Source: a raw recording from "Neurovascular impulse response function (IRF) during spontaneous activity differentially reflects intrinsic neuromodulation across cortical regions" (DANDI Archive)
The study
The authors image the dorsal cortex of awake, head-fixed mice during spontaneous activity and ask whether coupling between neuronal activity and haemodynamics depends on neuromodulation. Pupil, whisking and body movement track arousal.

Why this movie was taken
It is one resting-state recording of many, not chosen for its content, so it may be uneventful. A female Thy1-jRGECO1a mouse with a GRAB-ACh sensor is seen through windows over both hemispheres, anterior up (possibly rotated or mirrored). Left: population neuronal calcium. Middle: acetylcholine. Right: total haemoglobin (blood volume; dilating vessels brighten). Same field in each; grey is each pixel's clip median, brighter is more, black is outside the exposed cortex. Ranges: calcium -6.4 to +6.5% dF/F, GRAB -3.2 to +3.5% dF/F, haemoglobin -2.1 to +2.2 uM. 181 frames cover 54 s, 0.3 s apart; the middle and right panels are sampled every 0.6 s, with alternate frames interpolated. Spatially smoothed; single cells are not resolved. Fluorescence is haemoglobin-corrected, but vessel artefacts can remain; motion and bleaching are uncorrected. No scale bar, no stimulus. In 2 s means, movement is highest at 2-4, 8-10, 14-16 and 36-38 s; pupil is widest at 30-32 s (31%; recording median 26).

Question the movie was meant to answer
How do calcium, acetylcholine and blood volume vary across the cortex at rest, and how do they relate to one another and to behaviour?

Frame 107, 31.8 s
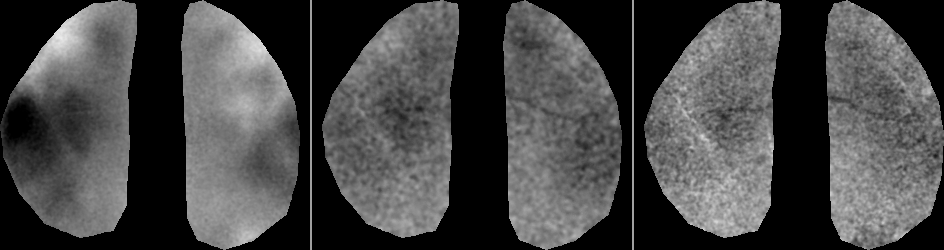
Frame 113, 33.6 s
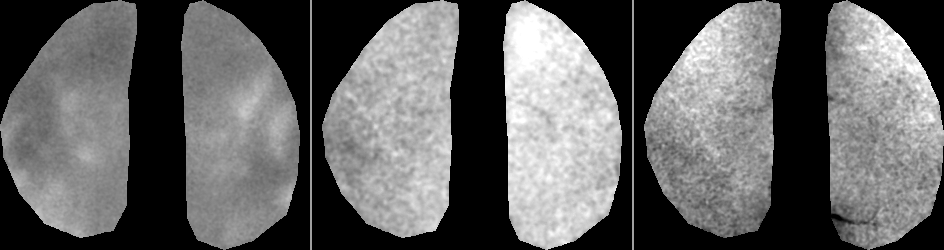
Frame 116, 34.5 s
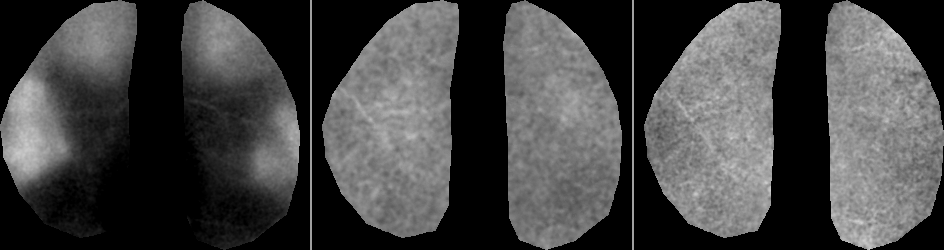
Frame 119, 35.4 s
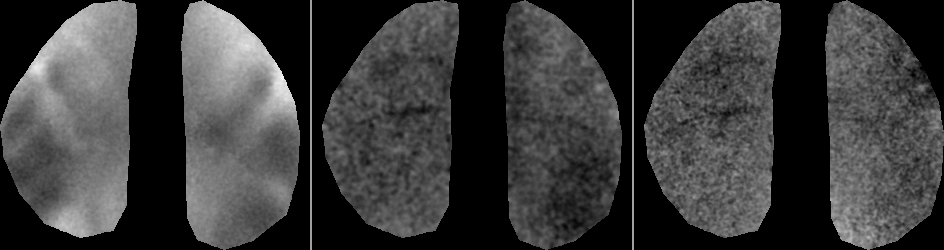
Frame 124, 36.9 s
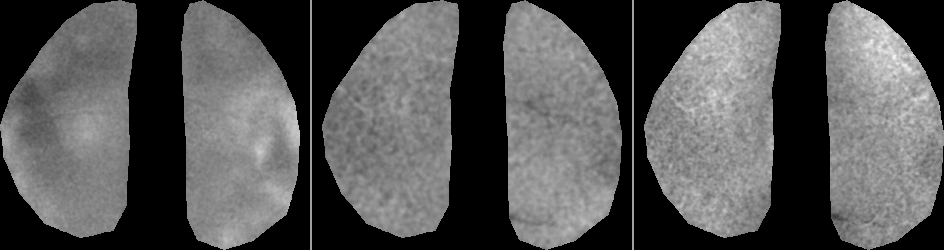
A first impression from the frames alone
A single-frame medial-posterior silence is very deep and sharply bounded, and its recovery tests what it is. Seen: at 34.5 s medial and posterior calcium falls to about the lower display limit while left lateral, right lateral and paired anterior sectors stay raised with steep borders. It was not present at 34.2 s and has recovered by 34.8 s. Haemoglobin shows no matching map. Similar but less complete splits are noted at 6.6, 11.1, 13.5 and 53.7 s. Known: population calcium signals fall at a rate limited by sensor decay, and recovery needs renewed firing. Inference: so large an excursion in about 0.3 s implies substantial tonic firing that stops together and restarts together, like a regional off-period in an awake mouse. The spared areas may have separate thalamic drive.

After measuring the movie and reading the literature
Brief paired dip in medial and posterior cortex
In one mouse, for one 0.3-second sample, calcium in the middle and back of both cortical hemispheres dropped well below its usual level while side and front areas stayed up; it is the strongest of four such dips in 54 s, and whether neurons fell silent cannot be told.

At 34.5 s calcium in medial and posterior cortex of both hemispheres really is low for one sample. Forty-four per cent of visible cortex lies below -4% dF/F, while left lateral, right lateral and anterior sectors stay near or above their median; the dark area reads -0.2, -5.4 and -0.6% at 34.2, 34.5 and 34.8 s. It is mirrored across the midline (r 0.87) and shows no excess of vessel-edge structure, so movement or a lamp flicker is unlikely. By one fixed rule there are four such paired dips in the 54 s, this being the deepest.

What cannot be tested comes first: there are no spikes, no 10 Hz frames and no raw fluorescence. Silence, and its cause, are therefore inference.

Three parts of the reader's description weaken. A broader dip at 24.0 s is as extensive and falls faster. The borders are ordinary, about 47 pixels wide. The haemoglobin and acetylcholine pictures at that moment are interpolated from neighbouring frames, so their lack of a matching map says nothing.

Nor does the kinetic argument carry the inference. Thy1-jRGECO1a has a reported half-decay of 110-180 ms in cells, so the fall needs about 6-7.5% of evoked fluorescence. That permits a sudden stop in firing but does not require it. Brightness is relative to a median, so absolute silence is unreadable. Because every third frame was kept, activity at 3-5 Hz is aliased, and a trough of a rhythm could look like one isolated frame.

The best reading is the deepest trough of a regional pattern the cortex visits throughout. Six components learned without neighbouring frames explain 94% of the map, ordinary for large-amplitude frames (91%), and close to its negative appears at 10.5 s. Matched surrogates make posterior-medial dips as deep (p 0.28). Two measurements go the other way: wide dips are commoner than in phase-randomised data (5 against 0.6; p 0.005 for the largest), and the four paired dips face no opposite flashes.

Repeats are weak. The rule finds none in the mouse's other run, none in two other mice, and two shallow dips beside three flashes in a third, although similar maps can be seen by eye in two movies. A link with arousal is not established.

Brief active and silent alternation, local or widespread, is described for resting wakefulness; posterior-medial 5 Hz bouts and ripple-linked retrosplenial deactivation are also in print. The source paper was not found; its record does not mention this. What remains new is one cortex-wide calcium example of the split.

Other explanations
1. A discrete regional off-period with near-total silence (about 15%). For: Thy1-jRGECO1a half-decay of 110-180 ms (cells, anaesthetised mice) lets 69-85% of evoked signal go in 0.3 s, so a 5.15-point fall needs 6.1-7.5 points of evoked fluorescence; excess of wide dips; 4 dips, 0 flashes. Against: with the slower published AAV half-decay (390 ms) 12.5 points are needed; no absolute floor is known; a partial fall fits; not found by rule in the same mouse's second run.
2. A trough of a roughly 5 Hz visual-retrosplenial bout as in PMC12894671 (about 10%). For: similar location. Untestable: aliased at 3.33 Hz.
3. Post-ripple retrosplenial deactivation, PMC9876570 (about 5%). Untestable: no hippocampal recording.
4. Illumination, motion or haemoglobin-correction artefact (about 5%). Against: sectors move oppositely, mirrored hemispheres, vessel/edge-scale energy at the clip median (rank 76 of 181), known modes. Not excluded: raw fluorescence and real Hb at 34.5 s are absent.
5. Processing artefact. Median subtraction is a fixed offset per pixel, and smoothing is 0.8-1.5 px, so neither can make a one-frame regional map. Taking every third frame can: it aliases 3-5 Hz activity and makes a longer or rhythmic change look like a single frame. Thus 'single frame' and 'about 0.3 s' are only bounds (below 0.6 s between recovered samples).
6. Vascular cause: the change is too fast; real Hb in dark and spared ROIs swings together (+0.86/+0.74 uM at frame 115, +0.01/-0.24 at 117).

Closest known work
Nearest opened: PMC5401891 (passages), Shimaoka 2017: voltage imaging of slow waves from anaesthesia towards waking; reviews active/silent alternation of hundreds of ms in resting wakefulness, local or global. Same: brief, regional, recurring motifs. Differs: voltage, depolarising events, recovery from anaesthesia. What is left as new: only a cortex-wide calcium example with this medial-posterior versus lateral/anterior split.
PMC12894671 (opened): awake voltage imaging, 5-Hz bouts with hyperpolarisation in V1 co-occurring in retrosplenial cortex. Differs: rhythmic, V1/RSC only.
PMC9876570 (opened): voltage deactivation around awake ripples, strongest in agranular retrosplenial cortex. Differs: ripple-triggered average.
PMC6510533 (abstract only): fluctuations largely bilateral, most near the midline.
PMC7758068 (opened): head-fixed mice often fall asleep during imaging; a caveat only.
PMC6181368 (opened): sensor decay. PMC11177117 (opened): system. PMC6632233 (title only, from the list): could not be opened.

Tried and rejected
Fall too fast for the sensor: rejected. Unusually sharp borders: rejected. Motion signature: none found. Hb absence at 34.5 s: void, interpolated. Delayed Hb map: clip-wide calcium-Hb map correlation peaks at 0.9 s (mean r 0.29) but single events scatter with SD about 0.28; this event gives -0.33 at 0.9 s and +0.38 at 2.1 s, so one event decides nothing. GRAB-ACh in the dark ROI falls from +2.0% at 33.6 s to -1.5% at 35.4 s, within a trace of SD 1.1: no link claimed. My earlier comparison of PCA fit with all frames (median 70%) was unfair to amplitude and is replaced by the 20 largest frames. Arousal as cause: dropped as a claim. Autocorrelation is lower in small-pupil bilateral movies (0.26, 0.43, 0.34) than larger-pupil ones (0.69, 0.53), but the small-pupil blockade movie gives 0.54, and the same mouse's other, smaller-pupil run has 0 dips by rule. Within the movie, frame-to-frame change versus movement rho -0.44, p 0.02; dip area rho -0.33, p 0.09; global mean rho +0.40, p 0.04; three tests, uncorrected. One script failed part-way and was repeated.

